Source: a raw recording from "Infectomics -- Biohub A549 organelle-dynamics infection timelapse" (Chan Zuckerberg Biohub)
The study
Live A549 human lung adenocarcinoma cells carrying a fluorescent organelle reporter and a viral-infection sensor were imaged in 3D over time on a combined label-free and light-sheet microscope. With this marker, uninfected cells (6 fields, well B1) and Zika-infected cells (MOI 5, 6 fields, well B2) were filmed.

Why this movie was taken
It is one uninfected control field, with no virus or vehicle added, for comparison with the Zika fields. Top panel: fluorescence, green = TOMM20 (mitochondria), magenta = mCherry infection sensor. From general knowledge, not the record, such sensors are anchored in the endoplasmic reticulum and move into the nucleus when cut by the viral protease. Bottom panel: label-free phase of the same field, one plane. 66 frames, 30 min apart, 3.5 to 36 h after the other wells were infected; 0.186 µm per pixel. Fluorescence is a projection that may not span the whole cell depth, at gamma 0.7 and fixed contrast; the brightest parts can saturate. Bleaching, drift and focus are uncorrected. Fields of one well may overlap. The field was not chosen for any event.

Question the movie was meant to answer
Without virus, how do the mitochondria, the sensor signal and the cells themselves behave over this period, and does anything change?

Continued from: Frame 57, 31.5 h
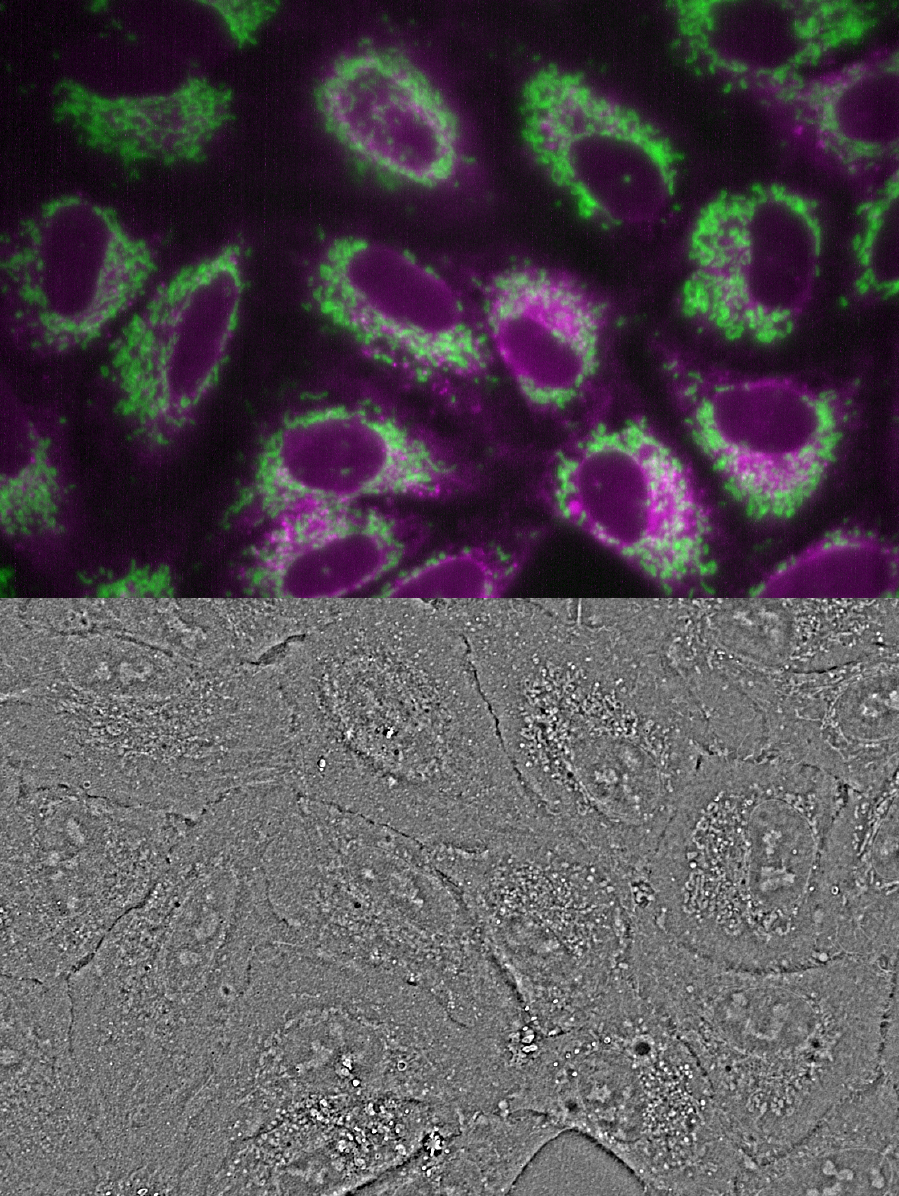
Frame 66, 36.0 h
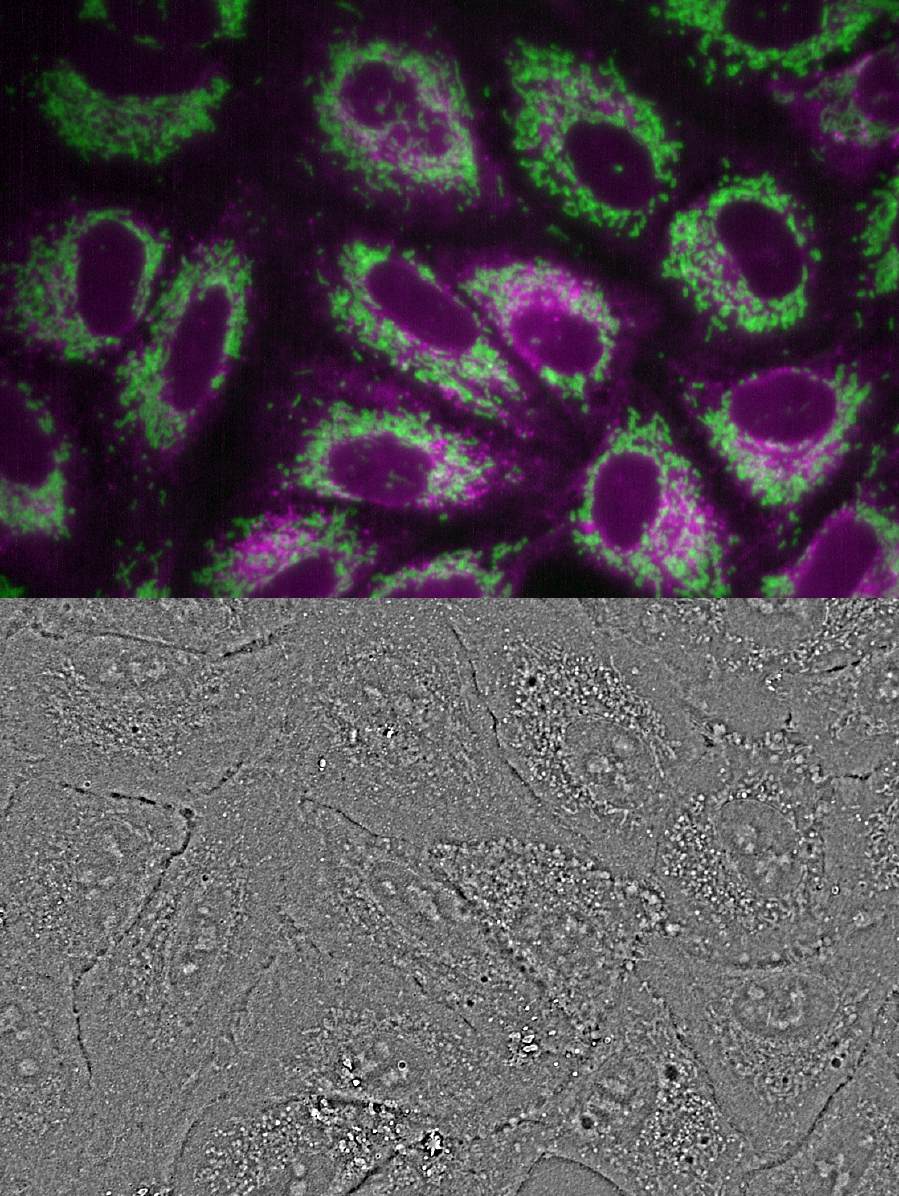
The cells end the recording in interphase, about 15.5 h after the last visible cleavage. Daughters born by about 10-12 h would now be some 24-26 h old, about one population doubling of A549 elsewhere (23.6 h; PMC7781920), and the sister that re-spread near the upper right at 4.0 h, now half out of view, has apparently gone some 32 h without dividing. Cycle timing alone, my earlier preference, looks weaker for that cell. A general arrest is not needed, however: in two other uninfected fields of this well, cells still round up or cleave between 22 and 36 h, one of those fields being just as crowded. Medium depletion or illumination severe enough to stop division is therefore unlikely, and the lull may be mostly cycle spread and chance among few cells, with local crowding possible.

The cells still move. The lower-border cell separates from its upper neighbour by 34.5 h, while the small central cell spreads alongside its neighbour and turns its nucleus more crosswise. The visible lower gap shrinks, partly as it drifts out of the field, but bare substrate remains at 36.0 h.

The two upper right cells regain fuller mitochondrial rings, so ring and crescent are interchangeable interphase arrangements. TOMM20 networks stay tubular, without lasting fragmentation.

The large sensor body keeps its dark phase partner throughout but dims by about a quarter while sensor elsewhere holds steady, through slow degradation or by leaving the imaged depth. Nuclear sensor shows no consistent rise, leaving diffuse nuclear signal and puncta as the uninfected baseline.

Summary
Uninfected A549 cells migrate, divide and rebuild their organelles, turning two groups into a nearly continuous sheet. At 3.5 h the groups face bare substrate. Lamellae lead and TOMM20-labelled mitochondria follow. The upper gap closes by about 19.0-19.5 h, while the lower one shrinks but remains open at 36.0 h.

A rounded cell re-spreads at 4.0-4.5 h, probably leaving mitosis. Nine cleavages follow between 6.5 and 20.5 h, with a few more probable ones cut by the field border (for example 9.0 and 18.0 h). Where rounding was caught, mitochondria usually become short, scattered pieces. Daughters then rebuild dense perinuclear networks within roughly an hour, probably by renewed fusion and regathering along microtubules. Division briefly reopens substrate, but re-spreading daughters help to close it.

After 20.5 h no further cleavage is seen. Interphase cells shift and turn their nuclei relative to mitochondria and sensor puncta, so rings and one-sided crescents interconvert. Networks show no lasting fragmentation, and no cell visibly dies.

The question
The movie answers this largely. Mitochondria remain networked at 3.5, 12.0, 18.0, 25.0 and 36.0 h; lasting change is confined to their arrangement, while mitotic fragmentation (for example 13.0 and 15.0 h) reverses. Diffuse nuclear sensor and cytoplasmic puncta are present from 3.5 h. The nuclear level shows no lasting rise, while in a Zika-infected field some nuclei become three or more times brighter than any here by about 20 h. Faint nuclear signal is therefore baseline, and only a strong rise would point to infection. Both labels dim at about 22-26 h and recover from 26.5 h, as in other fields filmed in parallel, so this is optical. Cells change most, becoming crowded and ceasing visible division after 20.5 h. Other uninfected fields of the well keep dividing up to 36 h, so the lull is probably local and partly chance rather than a general arrest. Bleaching and focus shifts are uncorrected, so small sensor changes cannot be excluded.

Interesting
1. Diffuse sensor refills daughter nuclei without virus (18.0 and 21.5 h). A free, importable reporter pool could explain this; mCherry enters nuclei without virus in other cells too (PMC13399571). I am fairly sure of the refilling, less of its source. Blotting for cleaved mCherry, fractionation and photobleaching nuclear sensor in newborn daughters would test it.

2. Nuclei repeatedly turn or slide beneath the mitochondria and puncta (22.5-25.0 h, 26.0-27.0 h), which can uncover nuclear sensor and mimic activation. The movement is well supported; motor or actin forces are a guess. Labelling centrosomes and microtubules, then inhibiting dynein or myosin II, would help.

3. The 15.0-15.5 h division is unequal: one daughter is about one and a half times larger in area, with more TOMM20 and about twice as many large sensor bodies, including the brightest. Size may account for much of this, chance partitioning of bulky endolysosomes for the rest. The brightest body coincides with a dark phase body from 19.5 to 36.0 h, which supports one distinct large compartment but not its identity. LAMP1 or LysoTracker, dextran uptake and many tracked sister pairs would test this.

